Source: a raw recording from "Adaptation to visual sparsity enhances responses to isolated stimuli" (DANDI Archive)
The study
The authors image genetically targeted optic-lobe neurons in living, head-fixed flies viewing light and dark patterns, and ask whether the ON (brightening) and OFF (darkening) pathways adapt to stimulus sparsity, that is, whether contrast changes are rare and isolated or dense.

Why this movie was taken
It is one of many recordings collected to measure responses of different cell types; it was not chosen for what it shows and may be uneventful. Mi1 neurons (ON-pathway medulla cells) of a female, 2-7 days old, express GCaMP6f (brighter = more calcium) and the light-gated activator Chrimson. One plane. Top: fluorescence. Bottom: change from each pixel's clip median (grey none, white brighter, black dimmer). First minute (0 to 59.29 s) of 10 min; 168 frames, each averaging 3 raw frames; the inferred rate of 8.45 raw frames/s makes times approximate. Stimuli and activating light, and their timing, are not recorded; no scale. Background subtracted, smoothed, fixed contrast. Speckle is photon noise; paired black and white edges may be tissue motion, faint stripes stray stimulus light. Bleaching is uncorrected.

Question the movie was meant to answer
Does Mi1 calcium fluorescence change during the recording and, if so, when, where, and locally or across the field?

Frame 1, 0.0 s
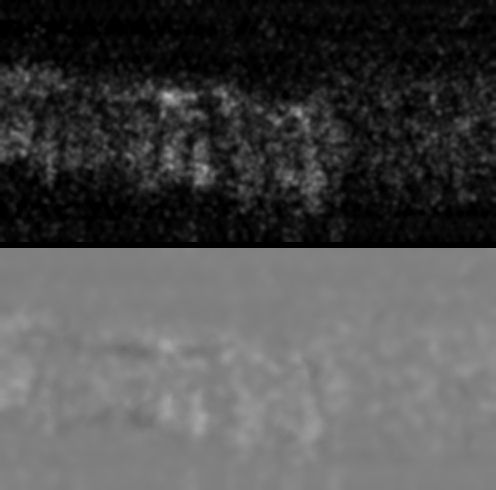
Mi1 neurons are the ON-pathway cells here, one per medulla column, so neighbouring cells sample neighbouring points in visual space. From other work, each sends a neurite through the medulla with arbors in layers M1, M5 and M9-10. Brightening hyperpolarises L1, which relieves its glutamatergic inhibition of Mi1; GABAergic circuits share in this sign inversion, and Mi1 still responds when it alone lacks the glutamate-gated chloride channel GluClα [PMC6845231]. Mi1 depolarises, calcium enters, and its cholinergic terminals excite the motion-sensitive T4 dendrites in M10. GCaMP6f reports that calcium with a lag of a few tenths of a second. Chrimson allows Mi1 to be depolarised directly, bypassing its visual inputs, which could help locate where any adaptation to sparse or dense contrast arises.

In this plane the Mi1 arbors form a band with two patchy strata, joined in places by vertical neurites, as expected for columnar cells. The strata are probably two of Mi1's arbor layers, but I cannot assign them. Several columns near the middle are brightest, which may reflect expression or focus as much as calcium. Mi1 calcium appears modest: many arbors sit slightly above their clip median, most clearly in a few columns and at one edge of the band. Thin dimmer fringes along the strata suggest slight tissue displacement, so one frame cannot establish a response.

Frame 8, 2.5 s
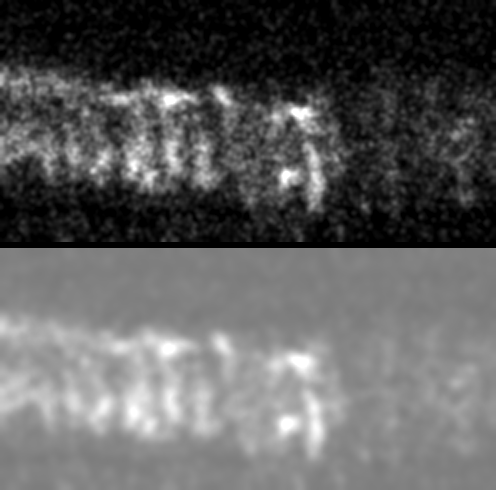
Mi1 calcium rises and falls twice, first in a staggered order and then almost everywhere together. At about 0.4 s a group of central columns brightens first, and centre and bright edge peak by 0.7 s. Processes beside a quieter gap peak near 1.1 s, while a separate outlying pair beyond it keeps climbing to its maximum at 1.8 s, when the rest of the band has largely dimmed. The second episode begins at 2.1 s and peaks across the band at 2.5 s, with columns from edge to pair at more than three times their clip medians. The far end looks weak in absolute signal, yet it more than doubles its own median, so it is dimly labelled rather than left out.

Both strata brighten in the same columns, as expected if depolarisation spreads through each columnar cell. Tissue beyond the band stays near baseline, so sideways motion or stray light explains this poorly, though a focus shift could contribute.

The staggered first episode fits contrast reaching different points of the retinotopic map at different times. The synchronous second could be shared visual drive or Chrimson activation; without stimulus timing, I cannot tell which. Most columns lose their first rise within about 0.7-1 s, which suits brief drive filtered by GCaMP6f.

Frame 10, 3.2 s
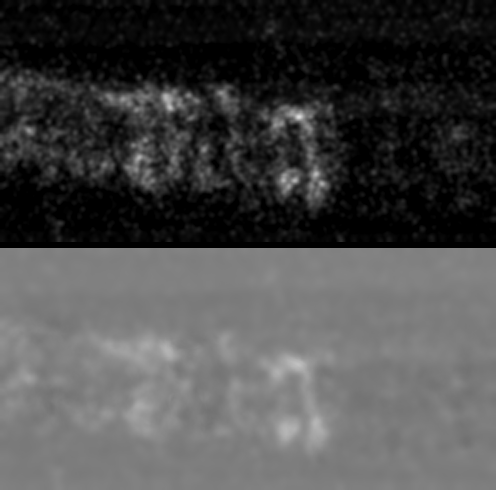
Mi1 cells are now clearing the calcium from the broad second episode, and no new rise is visible. The decline is uneven: by 2.8 s the columns toward the band's bright edge have lost nearly half of their rise, while the outlying pair has lost only about a quarter. By 3.2 s most columns are close to their median, only that pair and part of the central group stay clearly raised, and the far end has already fallen below its median.

This fall over about 0.7 s fits drive ending or being opposed by inhibition, with pumps and exchangers removing calcium and GCaMP6f releasing it with its own delay. The pair also outlasted its neighbours in the first episode, so its persistence is probably local: longer visual drive at those retinotopic points, or slower clearance. Stronger expression alone would scale the signal without delaying its fall. In the pair, both arbor levels and the neurite joining them stay raised, supporting a whole-cell response.

Faint banding across cell-free tissue, perhaps stray stimulus light, slightly blurs the baseline at 3.2 s.

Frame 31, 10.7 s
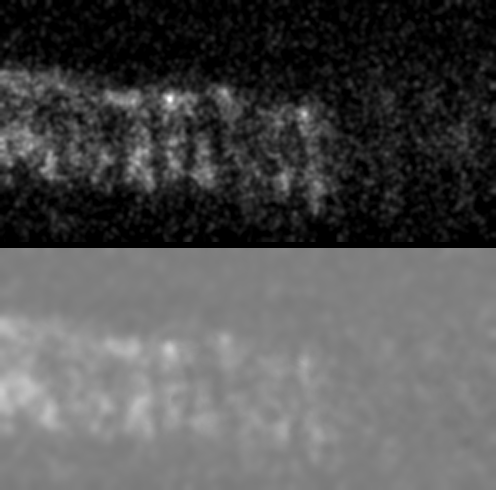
Mi1 calcium settles into a regular rhythm, with the whole band rising and falling about every 2 s. After the 2.5 s peak, broad rises peak near 4.6, 6.4-6.7, 8.5 and 10.7 s, each more than doubling the clip median at the bright edge and about doubling it in the centre. In between, at about 5.7, 7.8 and 9.9 s, columns fall to or below their medians. The same columns take part each time: the bright edge rises most at the start, and the outlying pair is smaller relative to its median and slightly later, by about 0.1 s. Views taken at different phases, such as 9.2 s on the falling side and 10.7 s at a peak, therefore favour different columns without the recruited set changing.

Such even spacing points to one repeated event shared across the retinotopic map, such as full-field brightening every 2 s relieving L1's inhibition; pulsed Chrimson light would look alike. Mi1 cells in another fly, without Chrimson, pulse at the same interval, so visual drive is sufficient. The small lag could reflect response delays or uneven illumination of the eye. Slight displacement accompanies some troughs, and medians raised by frequent pulses could make rest look like a dip, so inhibition is not shown.

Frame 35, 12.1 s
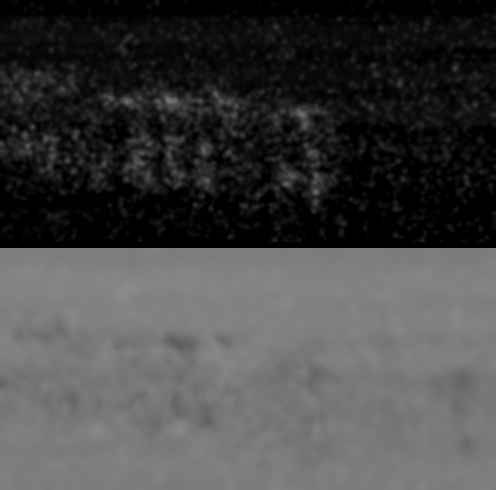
Mi1 cells complete another pulse of the 2 s rhythm and return to a trough, with columns clearing at slightly different times. Columns toward the bright edge, strongest at 10.7 s, are already declining at 11.0 s, when the outlying pair and the processes beside the central gap reach their peak in both strata. By 11.4 s edge and pair are back at their medians, but central columns remain modestly raised and one column beside the gap stays bright, especially in one arbor. Most of the band is below its median at 11.7 and 12.1 s.

The pair fades before that nearer column, so this is not a simple sweep across the retinotopic map. A shared event followed by different response delays or durations in each column would suffice, and local contrast could add to the differences. Here the pair does not outlast its neighbours, weakening slow clearance as its fixed property.

Far-end arbors fall too. Because regular pulses raise each median above rest, these dips probably mark the lull between pulses rather than proven inhibition.

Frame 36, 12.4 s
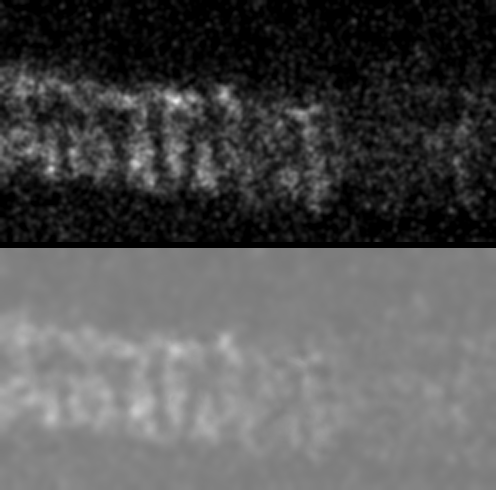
Mi1 cells across the band have taken up calcium again within about one frame, about 2 s after the previous peak, so the rhythm continues. Columns from the bright edge through the centre double their medians together in both strata, and several linking neurites brighten too, so whole columnar cells are probably depolarising. The outlying pair and far end rise as well, each from well below to nearly half above its median; the far end looks faint chiefly because its label is dim.

Tissue beyond the band stays near baseline, which argues against stray light as the source of the rise; a focus change could contribute but would not readily recur on this schedule. The speed and spacing fit shared drive to all columns, such as repeated large brightening relieving L1's inhibition, or pulsed Chrimson activation. This pulse resembles the previous four and is smaller than the 2.5 s rise. The pair trailed the edge in the last pulse too, so its lower level here may simply be lag. The quick recovery also supports reading the preceding dip as a lull.

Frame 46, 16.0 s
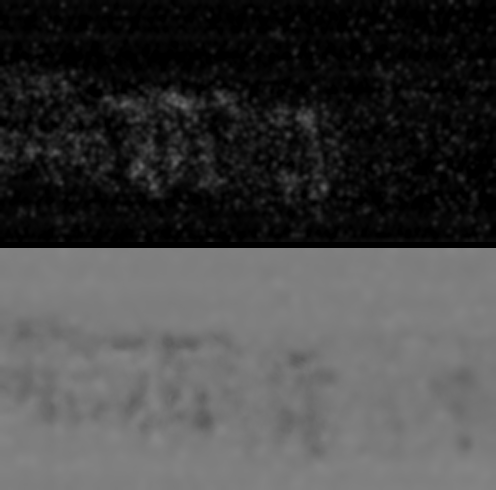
Mi1 cells end the 12.4 s pulse, deliver one more broad pulse on the same 2 s schedule, and then fall quiet. In both, the outlying pair peaks late. At 13.1 s it is the most strongly raised compared with 12.4 s, in both strata, while columns toward the bright edge are fading; the last pulse peaks at 14.6 s at the edge, and by 15.3 s the pair climbs further as the edge declines. The weak pair at 12.4 s was therefore lagging, not left out. The repeated order could reflect response delays or a recurring spatial sequence of light.

Seven pulses have now come at about 2.0 s intervals since 2.5 s. The last six differ little in height, reaching 2.2-2.4 times median at the edge, so these columns show no progressive fatigue. Mi1 cells in another fly, without Chrimson, also give seven pulses with this spacing and then stop, which makes repeated brightening of the visual field the likeliest drive.

At 16.0 s arbors across the band, including the far end, sit below their medians without clear paired bright edges, so lowered calcium is more convincing than in earlier dips. Drive simply ending would suffice; darkening that restores L1's inhibition could add to it.

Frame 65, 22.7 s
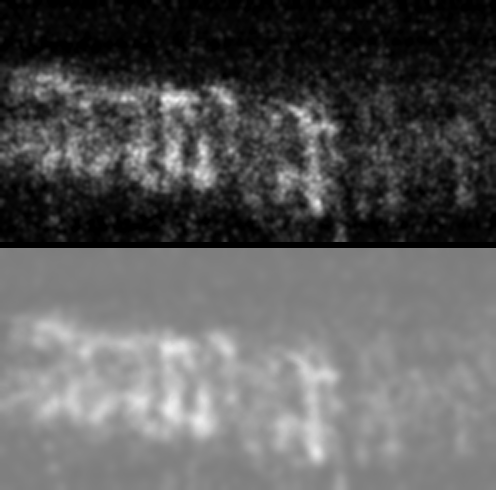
Mi1 cells stop their 2 s pulsing, enter a sustained quiet phase and then load calcium together. From 16.0 to 22.0 s both strata stay below their medians throughout, without even a brief episode. Most columns sit at about a third to a half of median, a steady floor that probably represents rest. The dimmed columns are the same ones that later brighten, so lowered calcium fits better than the slight displacement near 16 s. It also supports the idea that the earlier pulses raised the medians above rest. Withdrawal of excitatory drive, perhaps a dark or unchanging screen, would suffice; added inhibition is not required.

The rise starts at 22.4 s, with the outlying pair slightly behind. By 22.7 s the bright edge, centre and pair are all near three times their medians, in both strata and along linking neurites, and the far end doubles. This is similar in breadth and somewhat smaller than the 2.5 s rise. It points to input shared across the retinotopic map, such as a large brightening after a pause, or to Chrimson activation. A focus change alone would not readily explain such a field-wide gain. Since this rise does not yet exceed the 2.5 s one, nothing here shows that rest primed the cells.

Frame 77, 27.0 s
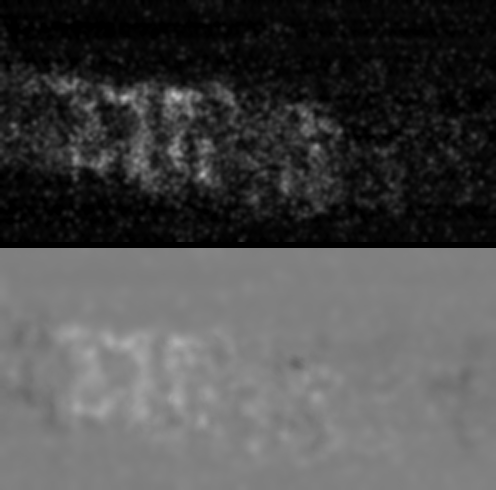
Mi1 cells stay loaded with calcium for about 3 s, longer than in any earlier episode, but in two peaks rather than one plateau, before most of the band falls close to its median by 27.0 s. Bright edge, centre and outlying pair peak together near 23.1-23.4 s at about 3.5 times median. Centre and pair then sag to about 2.5 times by 24.5 s, and a second, larger rise follows. The pair peaks at 25.2 s and loses half its rise within one frame. The bright edge and centre hold near 4 times median until 25.6 s, with columns between them strongest in the lower arbor, and then drop steeply by 26.3 s.

From other work, an Mi1 step response peaks and decays toward a plateau within 2 s [PMC6845231], so the second peak probably needs new contrast. A bright feature leaving the pair's retinotopic points before the edge's would explain the late order. Mi1 cells without Chrimson in another fly also give a double peak at this stage of the recording, so visual input is sufficient. Here the pair fades before the columns nearer the edge, so the earlier edge-before-pair order is not fixed. Small dark patches at 27.0 s may include slight movement.

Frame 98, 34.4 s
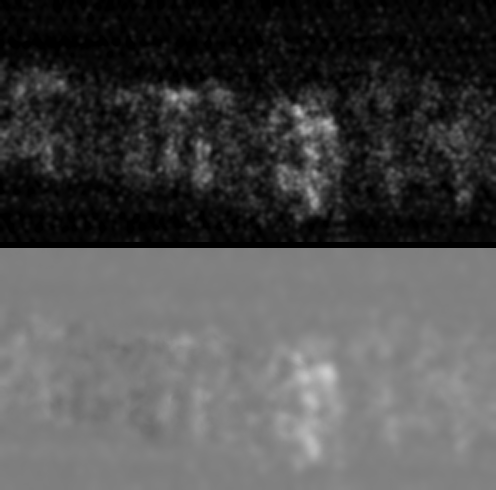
Mi1 cells switch from broad, shared calcium changes to activity confined to a few columns. First, calcium drops across the whole band by 28.4 s, back to about the floor seen between 16 and 22 s, so the end of the response is enough to explain it and added inhibition is not needed. It then recovers part-way, still below median through the main columns at 30.5 s, which suggests weak drive has returned.

By 31.2 s a far-end column has risen almost alone to about twice its median, with both arbors and the neurite between them visible. It holds that level to 34.1 s. Meanwhile the outermost bright-edge columns rise briefly at 30.9 and 33.0 s, and a central column slightly at 32.3 s. From 33.7 s the outlying pair and the columns between it and the far end join in both strata, and by 34.4 s they dominate while the far end is fading but still raised.

The far end was therefore able to respond strongly for its dim label. Such isolated activation argues against uniform Chrimson light and fits small bright features at separate retinotopic points, perhaps a sparser stimulus; the slow shift from far end to pair could also be one feature drifting. Slight movement around the pair cannot account for its whole-column gain.

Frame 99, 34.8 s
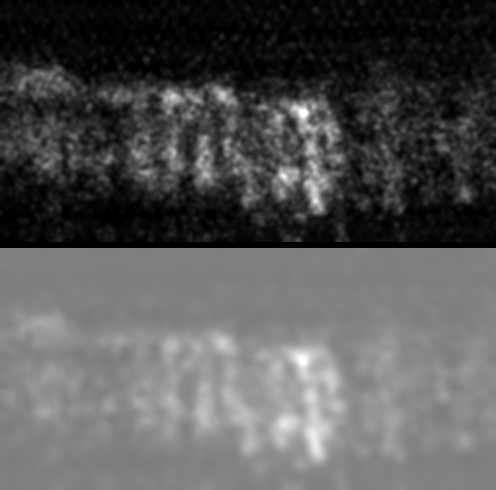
Mi1 activity is widening from the outlying pair to the central columns, so the isolated response at 34.4 s is becoming a regional one. Within about one frame, the pair and the columns just beyond it rise to about three times their medians. Calcium also rises steeply along a slanted neurite and its lower arbor in the gap beside the pair, and more modestly in the upper and lower arbors of several central columns. That gap therefore holds Mi1 processes that can respond; it is not simply empty of labelled cells. The bright edge gains least among the main columns, and the far end hardly changes.

The pair leads here, the reverse of the edge-before-pair order near 11 s, which further weakens fixed response delays as the explanation. Contrast reaching neighbouring retinotopic points in succession, or a second, larger bright feature, would fit; one frame cannot separate them. Within the pair, both the side facing the gap and the outer side strengthen, so this is new drive to the pair as well as its neighbours, and transfer of activity between adjacent columns need not be invoked.

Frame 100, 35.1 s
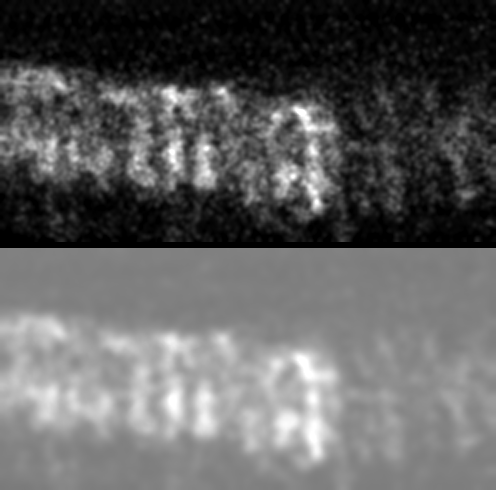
Mi1 activation has now reached the columns at the bright edge, so a response that began in the outlying pair spans most of the band. Calcium rises within about one frame in both strata there, most clearly in a row of separate lower arbors, while the central columns climb further. The pair stays strong, slightly above its level a frame ago, and the far end remains weak.

Over about 0.7 s the order is therefore pair, gap, centre, then edge, the clearest directional progression so far. A bright boundary crossing these retinotopic points could produce it, as could separate contrast events that happen to be ordered. The pair's persistence suggests continued drive more than a small passing spot, although GCaMP6f decay could prolong its signal. Spread between Mi1 cells is possible but not needed.

The processes in the gap also gain further, although the slanted neurite stands out less sharply now that its neighbours are bright. The advance therefore leaves no column behind it quiet, as expected for a large bright area or edge rather than a narrow stripe.

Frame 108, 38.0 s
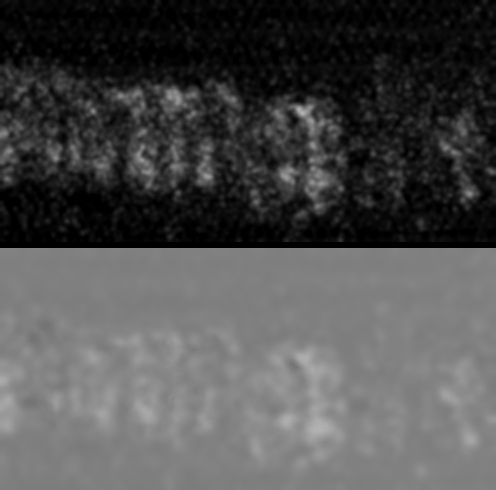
Mi1 cells sustain the regional response briefly, then a second wave of activity runs back along the band from the bright edge to the far end. Calcium is high from edge to pair at 35.5 s and eases by 36.2 s. The edge rebounds first, by 36.6 s, while the outlying pair is fading. The central columns follow at 36.9 s, strongly in their lower arbors, then the processes in the gap and the pair peak together at 37.3 s, the pair regaining most of its earlier height. The far end peaks last, near 37.6 s, at more than twice its median. By 38.0 s the pair and far end stand out above a band near its median.

A passive GCaMP6f decay cannot produce these ordered rebounds, so the columns received new drive one after another. A bright feature crossing the retinotopic map in about 1 s, opposite to the 34.4-35.5 s order, fits well. In another fly without Chrimson, Mi1 responds twice at this stage, the second time as a similar travelling response. The opposite orders make fixed response delays or one-way spread between cells still less likely. Stronger lower-arbor signal may reflect local calcium entry, or simply focus and the amount of membrane in the plane.

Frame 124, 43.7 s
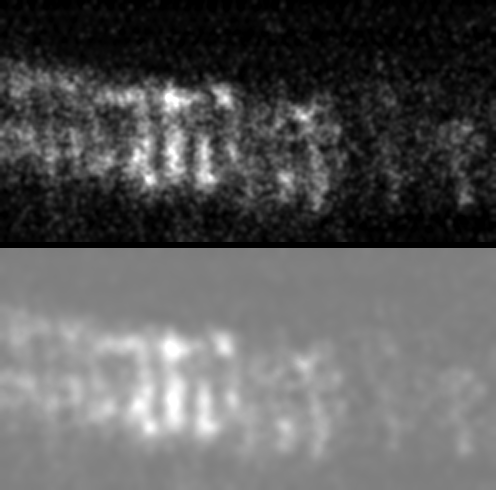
Mi1 cells pass through another field-wide low and then load calcium strongly, starting at the bright edge and centre. The bright edge falls first, dipping by 39.1 s while the centre and pair stay modestly raised. By 40.8 s both strata are well below median from edge to pair, at about the same floor as in earlier lulls, in the columns that later brighten and without clear bright counterparts. Loss of drive fits better than sideways movement and needs no added inhibition. At 41.5-41.9 s edge columns alone return to about their median, then fade by 42.6 s, so weak local input probably reached them during the lull.

At 43.3 s the edge, centre and gap rise together while the outlying pair is only at its median. By 43.7 s three central columns are brightest in both strata, while the edge, pair and far end gain less. As at 22.7 s, a large rise follows quiet, which could reflect recovered sensitivity. The unequal timing shows that local drive matters as well: the pair was equally quiet yet lags, as it did when activity ran from the edge to the pair near 37 s.

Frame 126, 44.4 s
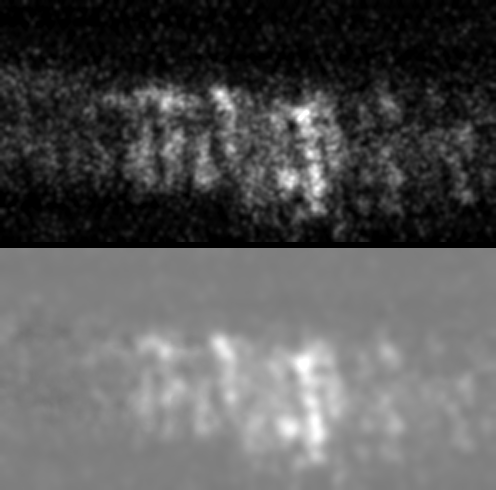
Mi1 activation is moving along the retinotopic map, with calcium clearing behind it. The outermost bright-edge columns are nearly back to their median by 44.0 s while the central columns stay strong. The slanted neurite and lower arbors in the gap peak at that point, as the outlying pair brightens. By 44.4 s the centre has lost more than half its rise, the pair leads among the main columns in both strata and along its linking neurite, and columns just beyond it rise too, steeply for their dim label.

This passage runs from edge to pair, like that near 37 s and opposite to that near 35 s, and clearance behind the front makes it the clearest so far. The gap columns take part at an intermediate time. A bright feature crossing neighbouring points in visual space fits well; ordered but separate contrast events remain possible. Opposing rises and falls are hard to explain by uniform Chrimson light or a whole-field focus shift, though a tilt could contribute.

The pair's low level at 43.7 s was therefore a matter of arrival time, and says nothing about whether rest restores sensitivity.

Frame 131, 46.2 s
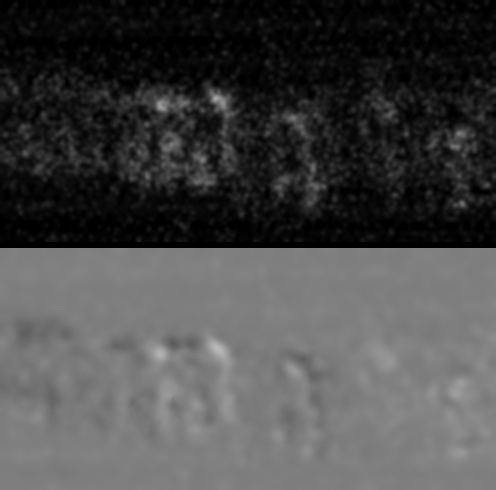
Mi1 activation carries on past the outlying pair to the far end, extending the edge-to-pair passage across nearly the whole band. The pair loses most of its signal by 44.7 s as columns beyond it rise, and a far-end column is strongest around 44.7-45.1 s in both arbors and the neurite between them. Continued travel of a bright feature across visual space fits this order well, better than a focus tilt alone.

A second rise overlaps the first. Bright-edge columns reload by 45.1 s and fade by 45.8 s, while the central columns, especially two upper arbors, stay raised through 45.8 s. The pair does not follow; instead the whole band drops by 46.2 s. This second rise may therefore be separate local contrast, or a passage cut short by darkening or loss of drive.

Dark fringes beside those upper arbors suggest slight displacement, so part of their prominence, and the small dips at 46.2 s, may not be calcium.

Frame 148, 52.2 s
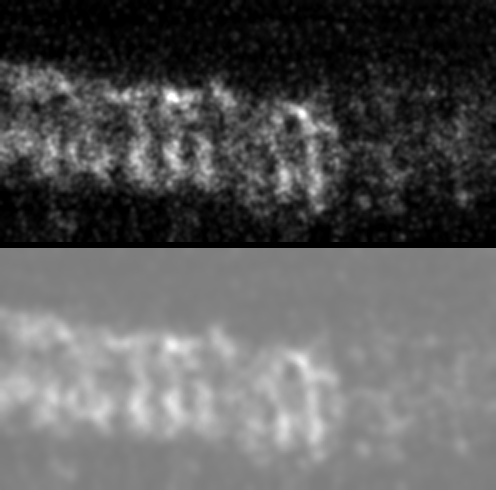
Mi1 cells go through another quiet phase of about 5 s, broken by small local responses, then load calcium from the outlying pair to the bright edge. At 47.2 s arbors in both strata are below median without bright counterparts, at about the same floor as in earlier lulls, so the fall that began around 46.2 s was probably a real loss of calcium despite the displacement then. One central column recovers slightly at 48.3 s, its arbors joined by a slanting neurite, but has faded by 49.0 s. The far end and the columns beyond the pair flicker up at 49.3 s, and those columns rise again at 50.8-51.1 s with the pair's outer side. Weak contrast at single retinotopic points could drive these.

At 51.8 s the pair and the columns beyond it have doubled, the centre has gained about a third, and the edge is only at its median. By 52.2 s both strata and several linking neurites are strongly raised throughout, while the far end gains less. A bright area reaching the pair's retinotopic points first fits this order better than uniform Chrimson activation. The pair rises strongly despite its recent activity, so complete rest is not required for a large response.

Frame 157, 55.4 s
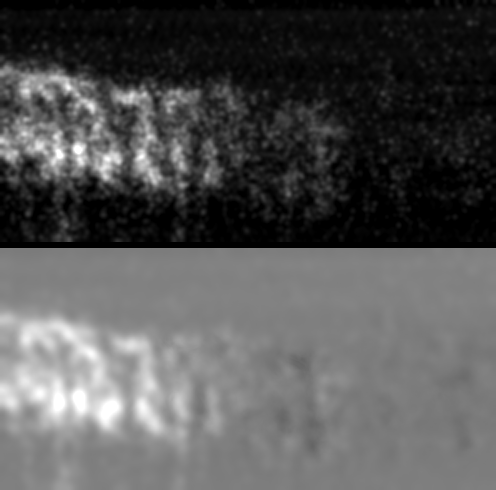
Mi1 columns first clear the shared calcium load, then activate in sequence from the far end through the outlying pair and centre to the bright edge. The broad response holds to about 52.9 s, peaking last at the edge, and wanes by 53.6 s, when the far end is already rising again. Columns just beyond the pair peak at 54.0 s, the pair and gap processes near 54.3 s and the central columns at 54.7 s. The edge peaks at 55.0 s and is still strongest at 55.4 s, with the pair back below its median.

Calcium clears behind the front, making this a cleaner passage in that direction than the one near 35 s and roughly the reverse of the one near 44 s. The front covers the band in about 1.5 s. A bright feature crossing visual space fits best; uniform Chrimson light or fixed delays fit poorly. The pair and centre exceed their levels in the broad episode, so that response had neither saturated GCaMP6f nor left them strongly depressed.

Thin neurites below active columns also brighten, probably linking to arbors outside this view. Displacement around the pair at 55.4 s means its dark patches are not clear inhibition.

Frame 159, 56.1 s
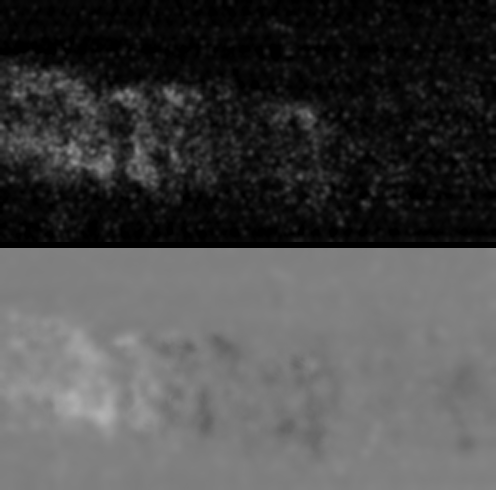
Mi1 columns near the bright edge are now clearing the calcium they loaded last, ending the passage from the pair to the edge with no new rise behind it. They lose much of their signal by 55.7 s and keep only a modest elevation by 56.1 s, strongest in the lower arbors nearest the centre. Both strata, and the thin neurites below them, fade together, so the whole columnar cell is probably repolarising while pumps and exchangers remove calcium.

The edge was last to peak and is last to clear, as expected if a bright feature has moved beyond these retinotopic points. This fall of about 0.7 s resembles earlier decays. Unlike the sequence near 37 s, no column rebounds, so a passive decline through GCaMP6f kinetics is sufficient here.

Some central arbors dip slightly below median, and far-end arbors stay low throughout, probably a return toward rest. Mixed bright and dark spots around the pair still suggest displacement, so added inhibition remains unproven.

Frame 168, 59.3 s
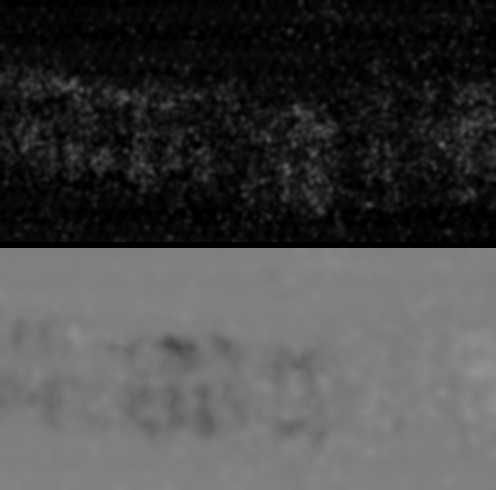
Mi1 cells finish clearing the last passage and enter another quiet phase. The bright-edge columns lose their remaining elevation by 56.4-56.8 s, and from there to 59.3 s both strata, from edge to pair, sit below median. The central columns dip most, in the same arbors that brightened earlier and without bright counterparts, so the central dips at 56.1 s were probably falling calcium more than displacement. The floor is no lower than in the lull from 16 s, so absent drive, as in a dark or unchanging scene, is sufficient and bleaching is not evident.

Small local responses continue outside the main columns. A far-end column lifts weakly at 57.2 and 58.6 s, with its neurite visible, and ends near its median, still above its floor. Columns beyond the pair rise alone for about one frame at 57.9 s. Weak local contrast fits, though a focus tilt could contribute.

Over the minute, Mi1 calcium clearly changes: in a 2 s field-wide rhythm, in longer broad episodes, and in local or travelling ones. Spatially patterned visual input explains the travelling ones best. Mi1 cells in a fly without Chrimson follow much the same sequence about 1 s later, so Chrimson is not needed to explain it. Any adaptation to sparsity cannot be judged without stimulus timing.

